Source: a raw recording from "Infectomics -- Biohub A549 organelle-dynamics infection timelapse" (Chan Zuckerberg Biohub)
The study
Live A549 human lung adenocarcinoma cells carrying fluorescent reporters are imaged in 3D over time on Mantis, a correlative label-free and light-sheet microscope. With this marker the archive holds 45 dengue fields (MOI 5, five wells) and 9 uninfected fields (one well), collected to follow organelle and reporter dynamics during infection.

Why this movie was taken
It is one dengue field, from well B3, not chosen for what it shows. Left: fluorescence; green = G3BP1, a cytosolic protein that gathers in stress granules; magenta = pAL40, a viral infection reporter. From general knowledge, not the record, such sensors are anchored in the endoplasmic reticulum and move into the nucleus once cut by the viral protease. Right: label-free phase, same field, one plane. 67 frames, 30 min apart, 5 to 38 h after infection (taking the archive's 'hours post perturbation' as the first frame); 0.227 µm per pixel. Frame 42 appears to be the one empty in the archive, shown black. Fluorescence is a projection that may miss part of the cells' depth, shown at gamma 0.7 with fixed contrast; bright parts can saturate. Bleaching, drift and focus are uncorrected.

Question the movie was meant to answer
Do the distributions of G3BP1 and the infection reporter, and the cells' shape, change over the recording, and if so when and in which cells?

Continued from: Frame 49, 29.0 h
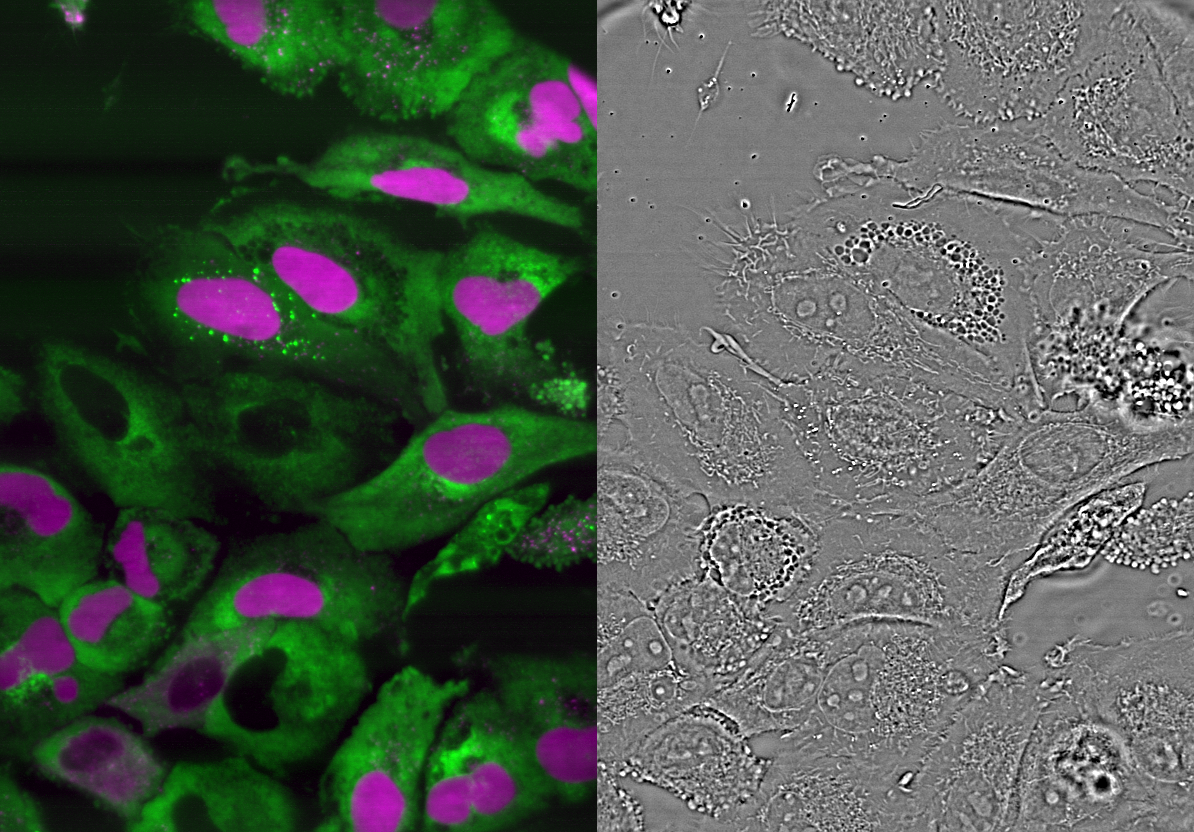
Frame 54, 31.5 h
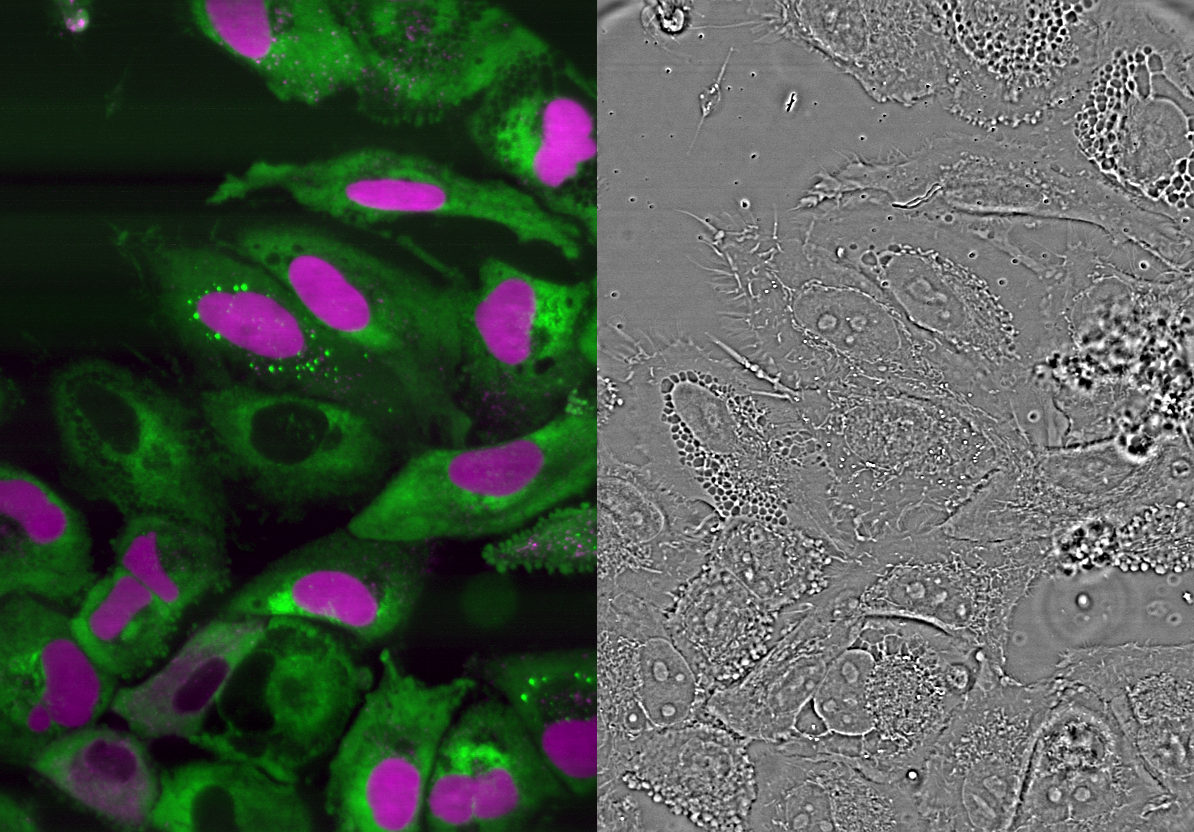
Reversible vacuolation now appears in one cell after another, while G3BP1 keeps reorganising on separate schedules. The smooth-G3BP1 sister lost most of its large vacuoles between 31.0 and 31.5 h, and the crowded lower-left cell cleared too. The upper-right and top cells swelled from 29.5 h; the upper-right cell's vacuoles grew fewer and larger, suggesting fusion. The left cell with a dark nucleus followed from 30.5 h, and the reporter-poor lower cell by 31.5 h, so vacuolation does not require nuclear pAL40. The vacuoles exclude G3BP1 and resolve, so swollen endosomes, macropinosomes or ER would fit. Uninfected fields of this dataset, handled alike, lack them, which makes imaging or medium alone an unlikely cause.

The granule-bearing sister keeps its foci, now mostly fewer and larger, probably by fusion. A reporter-positive cell at the lower right forms foci from 29.5 h. The lower central cell's G3BP1 tightens from a broad perinuclear brightening at 29.0 h into a compact juxtanuclear patch by 30.0 h, without visible granules first, so such patches need not be collected stress granules.

The collapsed bright-G3BP1 cell shrank to dark debris by 30.5 h, confirming death.

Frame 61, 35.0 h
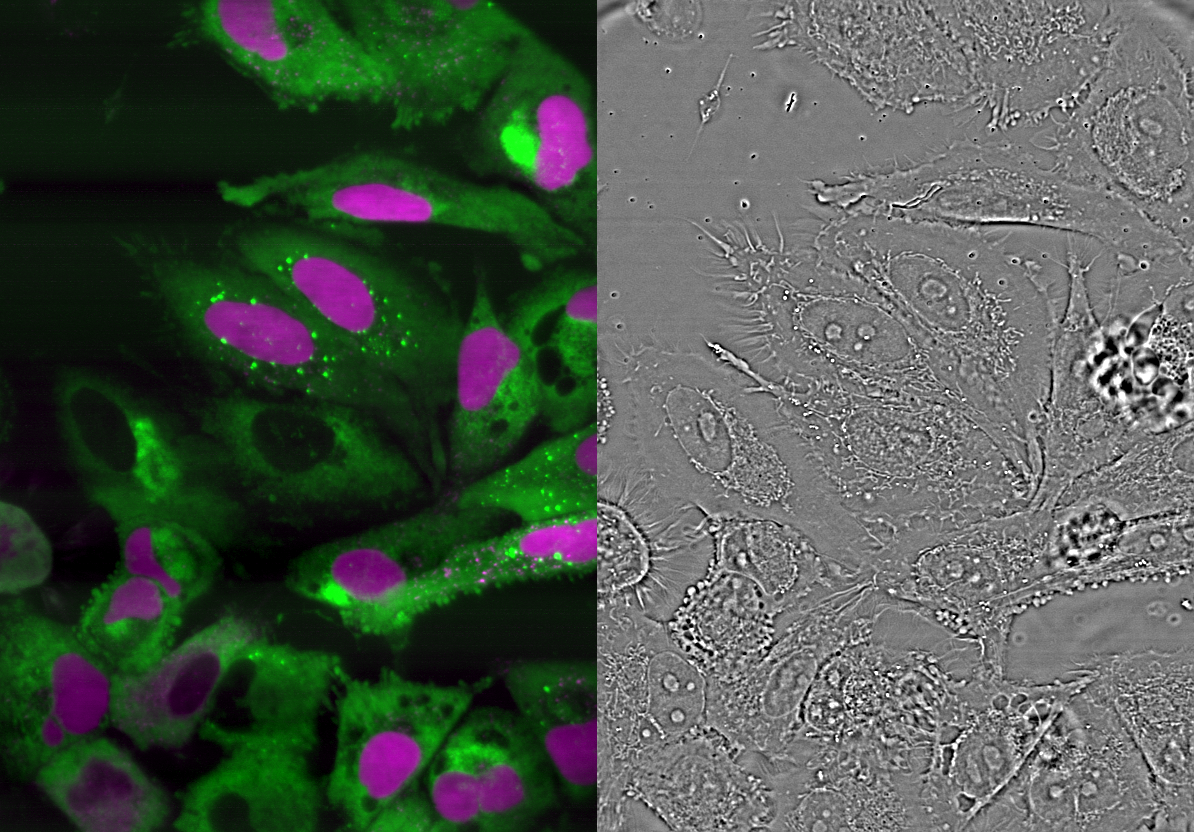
Stress granules are returning to a cell that had cleared them, besides reaching late first responders, so the response can come in repeated episodes. The elongated cell, almost free of foci since 26 h, was smooth at 34.0 h, speckled at 34.5 h and studded by 35.0 h: its second episode. The cell below the upper-right one formed small foci by 32.0 h and had lost them by 34.0 h. The smooth-G3BP1 sister formed foci by 34.0 h, about 11 h after its sibling. A bleb-covered cell entering from the right edge carries strong nuclear pAL40 and foci by 33.0 h. Dengue is reported to induce sporadic, oscillating granules in hepatoma cells [PMC5225315], so translation probably stalls and resumes on a cell-specific schedule.

Vacuolation again reverses. The upper-right cell cleared by 33.0 h while its juxtanuclear G3BP1 patch became compact and bright, and the reporter-poor lower cell cleared by 34.0 h. The left cell with the dark nucleus cleared between 34.0 and 35.0 h as a similar patch, faint since 32.5 h, sharpened, so this patch needs neither nuclear pAL40 nor visible prior granules. Large vacuoles now occupy a right-edge cell.

At the left edge, a cell rounded on retraction fibres by 35.0 h with pAL40 spread through it, consistent with mitosis, though death remains possible.

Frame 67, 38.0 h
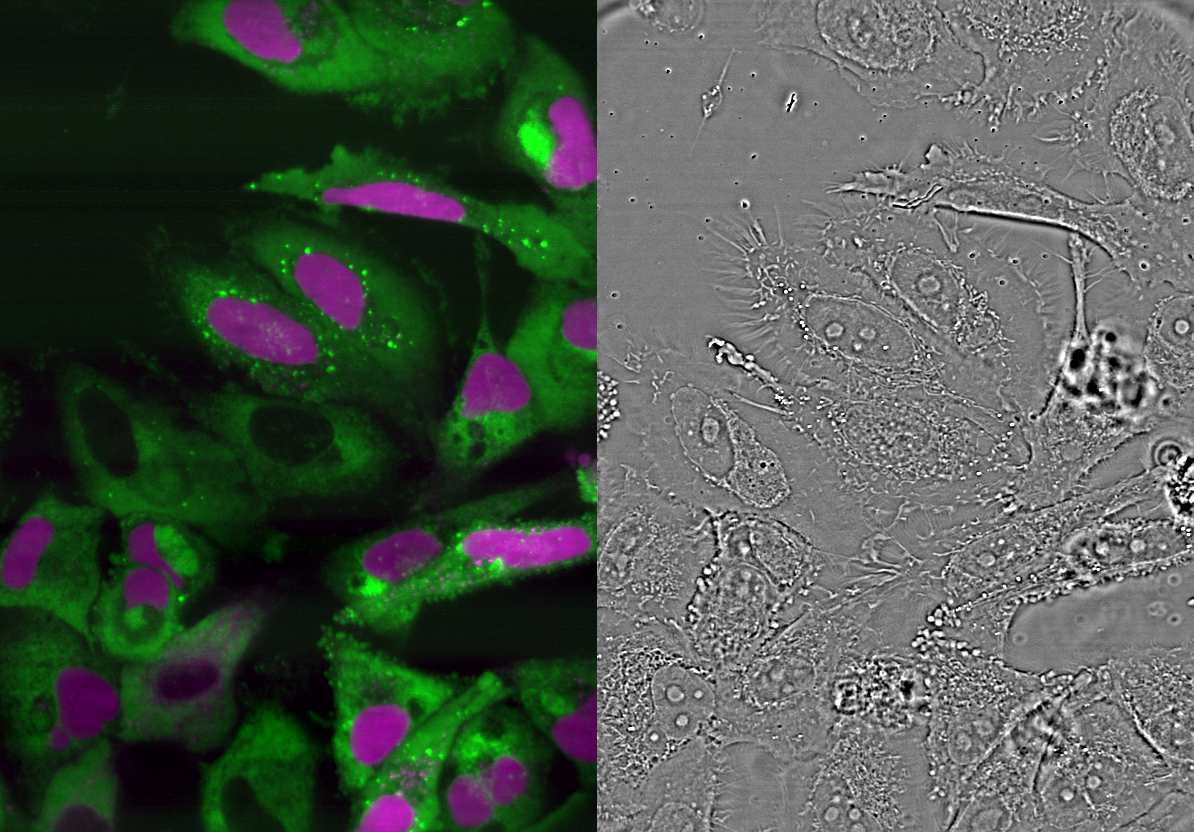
By the end of the recording, these cells are taking different courses: some renew granules, others recover, others die. The cell below the upper-right one, long filled with nuclear pAL40 and smooth since 34.0 h, forms a new set of scattered G3BP1 foci, clear by 37.5 h and larger at 38.0 h, consistent with translation stalling again. The elongated cell studded at 35.0 h loses nearly all its foci by 36.5 h, then fragments into blebs by 37.5 h. Granule loss can therefore precede collapse, so it does not by itself mean recovery. The reporter-poor lower cell, which had cleared its vacuoles, loses its G3BP1 signal between 35.5 and 36.0 h as it collapses into a vacuolated clump, so clearing vacuoles does not ensure survival either. Membrane rupture would fit, though rounding beyond the projected depth could contribute.

The left dark-nucleus cell's juxtanuclear patch fades abruptly between 36.0 and 36.5 h while the cell stays spread, so such patches are reversible; the upper-right cell's persists. The right-edge cell also clears its vacuoles. The rounded left-edge cell respreads with nuclear pAL40 by 36.0 h, favouring mitosis over death, though only one possible daughter is evident.

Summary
Dengue translates its RNA at the ER, where its protease should free pAL40 to enter nuclei; G3BP1 condenses into stress granules when host translation stalls. At 5 h, G3BP1 was smooth, pAL40 mostly punctate and the cells motile. Diffuse nuclear pAL40 was clear in one cell by 10 h, in several by 12 h and in most reporter-bearing cells by 19 h. Mitosis continued meanwhile, especially from 13.5 to 20.5 h, with pAL40 mixing through rounded cells and returning to most daughter nuclei. Probable stress granules appeared in one low-reporter cell at 15 h and dissolved within about 3 h; others followed at staggered times, and at least three cells formed them in two separate episodes. Juxtanuclear G3BP1 patches appeared from about 21.5 h, and large reversible vacuoles from 27 h. Probable deaths began around 24.5 h and continued to the end. The likely sequence is protease activity, then episodic translation stress, then varied outcomes, but individual cells departed from it.

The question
Yes, all three change, and infection is the likely cause. pAL40 becomes nuclear in most reporter-bearing cells between 10 and 19 h (compare 5, 12 and 19 h); a lower-left cell still has it mainly around a dark nucleus at 38 h. G3BP1 forms foci in a minority, including the bright-G3BP1 cell (19 h) and one daughter of the upper spread cell (26 h), whose sister follows by 34 h (both at 38 h). Shape changes include motility, mitotic rounding, vacuolation and collapse (26 and 38 h). Three uninfected fields lack sustained diffuse nuclear pAL40, and the times examined in them show no clear granules, patches or large vacuoles, although their cells also move, round up and bleb. They come from one well, so a well effect is not excluded. Without a viral marker, cells with little reporter cannot be called infected. Cells leaving view and the limited projected depth also prevent reliable counts.

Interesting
1. G3BP1 gathers into irregular juxtanuclear patches, sometimes without visible prior granules and once reversibly beside a nucleus lacking pAL40. It may collect at the centrosome or remodelled ER. I am confident of the patches, not their identity. Co-imaging ER, centrosome and dengue NS3 or double-stranded RNA would test this.

2. Granules recur in single cells: the large central cell (20.5 and 26.5 h), the elongated cell (17.5 to 25 h, then 34.5 h) and the cell below the upper-right one (32 and 37.5 h). Two sisters born around 14 h also started about 11 h apart. Dengue is reported to induce sporadic, oscillating granules in hepatoma cells [PMC5225315]; PKR activity may cross a threshold repeatedly. I am confident of the recurrence and delay, not their cause. Tracking many cells with a translation reporter, with and without PKR, could test this.

3. Large vacuoles swell and clear within hours in several cells, including ones with a dark nucleus, and one such cell later died. Another infected well shows similar vacuoles and the uninfected fields do not, so infection is a likelier driver than imaging or medium. Swollen endosomes, macropinosomes or ER could form them. I am confident of reversibility but not origin. Dextran uptake with endolysosomal and ER markers would test this.

